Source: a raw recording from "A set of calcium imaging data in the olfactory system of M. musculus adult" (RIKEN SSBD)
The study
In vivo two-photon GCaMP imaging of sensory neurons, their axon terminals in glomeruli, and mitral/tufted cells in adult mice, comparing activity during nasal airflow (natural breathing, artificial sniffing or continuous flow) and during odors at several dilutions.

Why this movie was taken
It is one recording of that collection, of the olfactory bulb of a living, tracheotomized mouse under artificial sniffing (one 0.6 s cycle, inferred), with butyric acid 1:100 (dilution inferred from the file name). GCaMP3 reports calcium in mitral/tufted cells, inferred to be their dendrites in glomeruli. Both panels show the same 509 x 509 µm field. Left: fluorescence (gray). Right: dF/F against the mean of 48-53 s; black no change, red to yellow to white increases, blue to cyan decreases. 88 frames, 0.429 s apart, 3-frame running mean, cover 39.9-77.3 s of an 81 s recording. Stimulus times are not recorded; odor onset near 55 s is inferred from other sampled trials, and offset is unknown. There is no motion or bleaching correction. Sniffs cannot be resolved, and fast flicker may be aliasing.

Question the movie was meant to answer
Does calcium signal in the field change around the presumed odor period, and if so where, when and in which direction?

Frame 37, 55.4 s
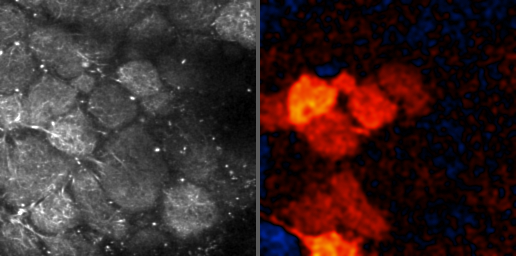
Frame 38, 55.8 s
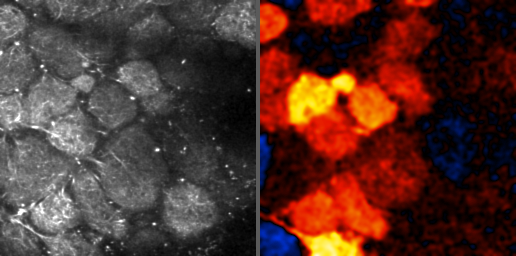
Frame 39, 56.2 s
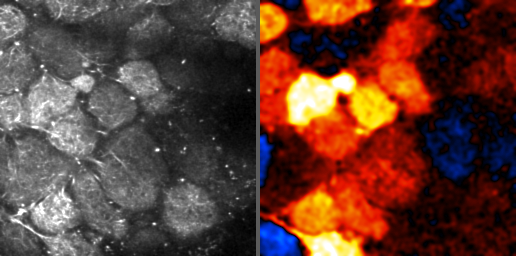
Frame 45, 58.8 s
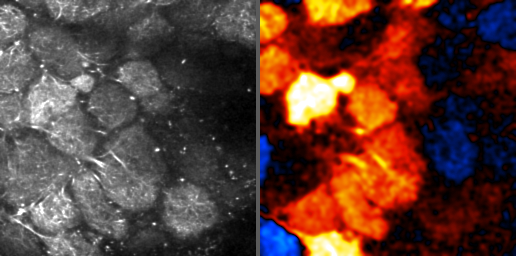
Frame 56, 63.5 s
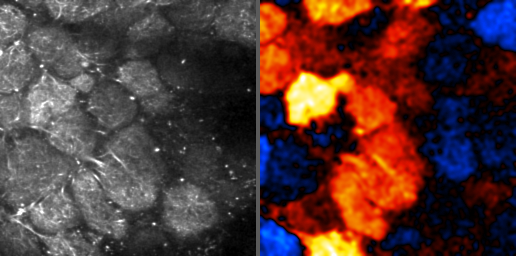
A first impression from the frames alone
A small silent unit beside the two strongest responders becomes active only after the odor. The frames show this patch slightly low at 54.9-55.4 s and near reference through the odor, although it touches the two largest rises in the field. From about 69.6 s, when the leader is at or below reference, the same place is a raised lobe that stays visible to 76.0 s and faintly at 77.3 s. The notes treat the large dim glomerulus as one off-responder and do not mention this lobe. Its silence beside the brightest units argues against scattered light or transmitter spillover. It may be a small separate glomerulus, or a dendritic territory held down by its active neighbours and then released (inference). Surround inhibition between glomeruli is established; such an adjacent silent-then-active unit is not explained by the background.

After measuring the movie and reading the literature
Small separate unit answers mainly after the odor
In one field of a mouse olfactory bulb, a small patch of dendrites beside two strongly odor-driven glomeruli behaves as its own unit in 3 of 3 repeats: it changes little during the odor, brightens by 30-43% when the odor response ends, and fades about twice as slowly as the larger glomerulus it seems to belong to.

Mitral and tufted cells gather their dendrites in glomeruli, each normally serving one odorant receptor. The first reader saw a crescent between two strongly driven glomeruli and a larger, dimmer one above, and proposed a separate unit, active only after odor. The tests of identity and cause (axon label, z-stack, receptor blockers, input imaging) could not be run; what follows concerns one lobe, one field and one odor.

The separate unit holds in 3 of 3 repeats. The lobe, about 50 x 32 µm, stays at +0.04 to +0.12 during odor while the leader is near +1.8, then reaches +0.30 to +0.43. At 71-74 s it keeps 59-69% of its peak, against 13-31% in the upper glomerulus; no upper patch matches it. Decay kinetics change over about 10 µm.

Before odor, non-overlapping discs at matched distance correlate 0.72-0.85 within the lobe, 0.19-0.26 across its border and 0.35-0.46 within the upper glomerulus. This replaces my earlier 0.84, which overlapped its own seed. Published basal activity is similar within a glomerulus, so a small glomerulus is the natural reading. Against it, the baseline dip is shallow, cross-border correlation is not zero, and the small neighbour correlates with the lobe in two repeats (0.40, 0.42). A domain within the upper glomerulus is not excluded.

Parts of the observation fail. The rise starts with the upper glomerulus's, near 67.6-68.1 s, not at 69.6 s. The early dip is within noise. 'Silent' is too strong: the core averages 1.1, 2.8 and 1.5 baseline SD above reference during odor and loosely follows the leader, consistent with leaked light.

Could processing make this? The 3-frame mean blurs timing by about a second and raises correlations, and light smoothing raises nearby correlations, but equally on both sides of the border at matched distance. Mean intensity, registration and offset checks leave the slow decay. Leak cannot make the late signal, because the leader is then below reference. The excerpt ends before the tail is over.

Release by the neighbours is untested. The leader's fall and the lobe's rise coincide in 3 of 3, but other units switch too, no suppression is reliable, and the lobe barely changes as the small neighbour fades. Literature weakens this mechanism.

The nearest paper opened already reports persistent OFF glomeruli, distinct from ON ones, in this compartment. What remains is one repeatable example, and a warning that touching glomeruli may be drawn as one. The source's Figure S4 was not seen.

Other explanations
1. Sub-glomerular domain of the upper glomerulus, for example dendrites of other cells (about 13%). For: simultaneous OFF onset, shallow baseline dip, cross-border correlation of 0.19-0.26; within-upper pairs vary widely (SD 0.18). Against: in 3 of 3 repeats cross-border correlation is below within-upper correlation at matched distance (0.35-0.46).
2. Scattered or out-of-focus light (about 3% for the OFF rise; likely for part of the small odor-time rise). For: dF/F climbs towards the bright rim; weak odor-time correlation with the leader (0.33-0.56). Against, for OFF: at 69.6-71.3 s the leader is below reference and the small neighbour at +0.27 or less while the lobe is at +0.23 to +0.42.
3. Out-of-focus part of the long-lasting upper-right unit (about 3%). For: it fits part of the lobe trace, weight 0.40-0.57. Against: pre-odor correlation -0.33, -0.20, 0.38, inconsistent in sign; trial-residual correlation 0.09.
4. Mechanism, held down by active neighbours then released (about 25%). For: the leader's half-fall (67.78, 67.59, 67.97 s) is within about 0.2 s of the lobe's half-rise (67.96, 67.57, 68.06 s) in 3 of 3. Against: other units switch then too; no reliable suppression (0 of 3); in repeats 1 and 2 no rise as the small neighbour fades from about 2.1 to 0.7, and only 0.05 to 0.07 in repeat 3.
5. Mechanism, sensory-neuron rebound, reduced input during odor, or odor-off airflow drive (about 30% together): untested.
6. Motion, bleaching or display scaling (under 2%): checks.

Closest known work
Nearest, opened: PMC13066794 (passages read). Two-photon imaging of mitral/tufted dendrites in mouse glomeruli; ON and OFF ensembles are nearly mutually exclusive, OFF responses persist long after odor, and release of inhibition is proposed but not shown. Same: OFF-dominant units with long tails. Differs: awake, GCaMP6f, 5 s odors, population level. What is left as new here is only this one example: an OFF unit touching two strong ON glomeruli, with a border visible in pre-odor activity.
Other papers opened (passages read):
PMC4219419: occasional mitral-cell OFF responses, none in almost 1000 external tufted cell-odor pairs; cells, not glomeruli.
PMC3578271: OFF juxtaglomerular cells and odor-inhibited glomerular neuropil.
PMC13116878: basal activity similar within a glomerulus and different between glomeruli; supports the border test.
PMC6367436: lateral inhibition from about 5% of surrounding spots, unorganized in space; weakens rival 4.
PMC8059884: suppressive mitral/tufted responses nearly always accompany reduced glutamate; weakens rival 4.
PMC3610170: offset responses can follow sniff bursts in awake mice; less likely under artificial sniffing (inference).
PMC6397952: ON/OFF-like concentration-change cells.
PMC11908152: excited and suppressed glomeruli coexist.

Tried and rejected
- Early dip as inhibition: 0 of 3 reliable.
- Late onset at 69.6 s: half-rise simultaneous with the upper glomerulus, 3 of 3.
- Leak as cause of the OFF rise: rejected; leak as part of the odor-time rise: kept.
- The seed correlation of 0.84 was inflated by overlap with the seed and smoothing; replaced by non-overlapping discs.
- Pre-odor correlations 'near zero' with all other units: not upheld per repeat (small neighbour -0.18, 0.40, 0.42).
- Extension of the upper-right unit: not supported.
- Drift, saturation, duplicate frames, black offset: no effect found.
- Source paper: not found.

